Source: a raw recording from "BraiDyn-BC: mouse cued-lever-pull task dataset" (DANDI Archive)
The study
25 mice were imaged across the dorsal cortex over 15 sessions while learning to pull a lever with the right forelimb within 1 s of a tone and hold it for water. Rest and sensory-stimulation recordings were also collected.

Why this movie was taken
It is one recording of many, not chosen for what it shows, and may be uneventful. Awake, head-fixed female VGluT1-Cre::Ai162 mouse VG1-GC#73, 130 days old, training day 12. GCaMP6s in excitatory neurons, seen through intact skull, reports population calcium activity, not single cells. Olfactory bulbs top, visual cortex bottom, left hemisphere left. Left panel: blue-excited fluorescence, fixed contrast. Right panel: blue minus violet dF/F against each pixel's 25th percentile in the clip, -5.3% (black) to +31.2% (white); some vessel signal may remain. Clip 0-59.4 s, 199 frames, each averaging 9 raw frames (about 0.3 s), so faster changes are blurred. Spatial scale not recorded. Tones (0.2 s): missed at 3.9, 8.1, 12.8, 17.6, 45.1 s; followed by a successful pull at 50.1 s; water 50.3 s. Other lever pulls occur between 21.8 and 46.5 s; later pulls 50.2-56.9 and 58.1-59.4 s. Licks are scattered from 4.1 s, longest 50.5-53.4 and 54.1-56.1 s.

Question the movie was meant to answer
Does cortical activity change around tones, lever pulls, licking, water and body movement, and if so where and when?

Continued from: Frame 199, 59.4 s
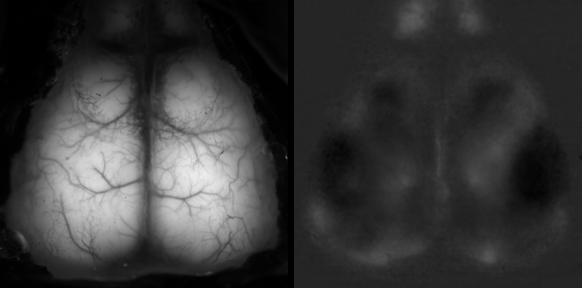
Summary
Excitatory neurons across the dorsal cortex fire as a linked network, through thalamus, callosum and corticocortical axons, and GCaMP6s reports their pooled calcium. In this mouse the network cycled between low states and broad, largely symmetric bursts every 3-6 s. Frontal motor and lateral, probably whisker, cortex usually rose before a lick or pull and peaked around its onset, often with retrosplenial or visual cortex. Limb and trunk somatosensory cortex jumped at the onset itself, peaked about 0.6 s later and faded last (13.2, 42.3 s), as body feedback would.

The first two bursts spread with licks just after missed tones, the next two with licks 0.5-1.0 s before them, and cycles continued without tones from about 21 to 42 s, mostly ending in self-initiated pulls. Visual cortex sometimes acted apart, in both hemispheres (13.2 s) or mainly the right, most strongly at 30.3 s (above 31%) and 36.6 s. During the 21.8-22.9 s pull, left forelimb cortex far outstripped the right. The rewarded trial began within a build-up, then surged from 50.4 to 50.7 s. Limb cortex stayed active continuously to 57.0 s, and the last small burst had drained by 59.4 s.

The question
Yes for movement, only partly for the rest. Limb cortex surged at all 13 onsets of licking or pulling, and its activity followed the load sensor closely (r = 0.94 over 2 s averages; 0.86-0.89 in two other recordings). Licks and pulls mostly coincide, so they cannot be fully separated. The clearest pull-specific sign is a left forelimb excess, strong at 21.9 s, smaller at 31.5, 37.8, 41.4, 46.8 and 50.4 s, and absent at 28.2 and 58.5 s. Mouth and face cortex stayed raised through the reward licks and fell after them. No tone response can be isolated: activity was rising before 3.9 and 8.1 s, bursts preceded 12.8 and 17.6 s, and the 45.1 s tone, without licking or pulling, was followed by no frontal or limb rise. A response may still exist, since in a day-4 recording of this mouse limb activity did rise after missed tones, usually with licking. Tone, pull, water and licking overlap at 50.1-50.7 s, so water has no separable effect. One rewarded trial, 0.3 s averaging and residual blood signal limit the answer; brain displacement was negligible.

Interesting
1. Lick and pull onsets recur 2.7-5.8 s apart, with and without tones, and cortex builds up before them. An arousal or movement rhythm could set them, and tone anticipation may contribute: licks at 12.3 and 16.6 s came before their tones. The link to movement is clear, its cause is not. Pupil, face and body video, plus tone-free rest recordings from this mouse, would test it.

2. Whisker cortex falls below reference while neighbouring limb and face cortex stays active (42.3 s), deepest on the right at 59.4 s. This could mean whisking stops, local inhibition acts or blood signal remains. The pattern is firm, reduced firing moderately likely. Whisker video, the violet channel alone and interneuron imaging would separate these.

3. The olfactory bulbs brighten 0.6-0.9 s behind limb cortex, so they often glow as other cortex fades, and stay bright through reward. The same lag appears in another mouse with brighter bulbs. Sniffing with movement could drive bulb neurons, or blood volume could shift. I am confident of the lag but not its source. Breathing recordings and a calcium-insensitive fluorophore control would help.

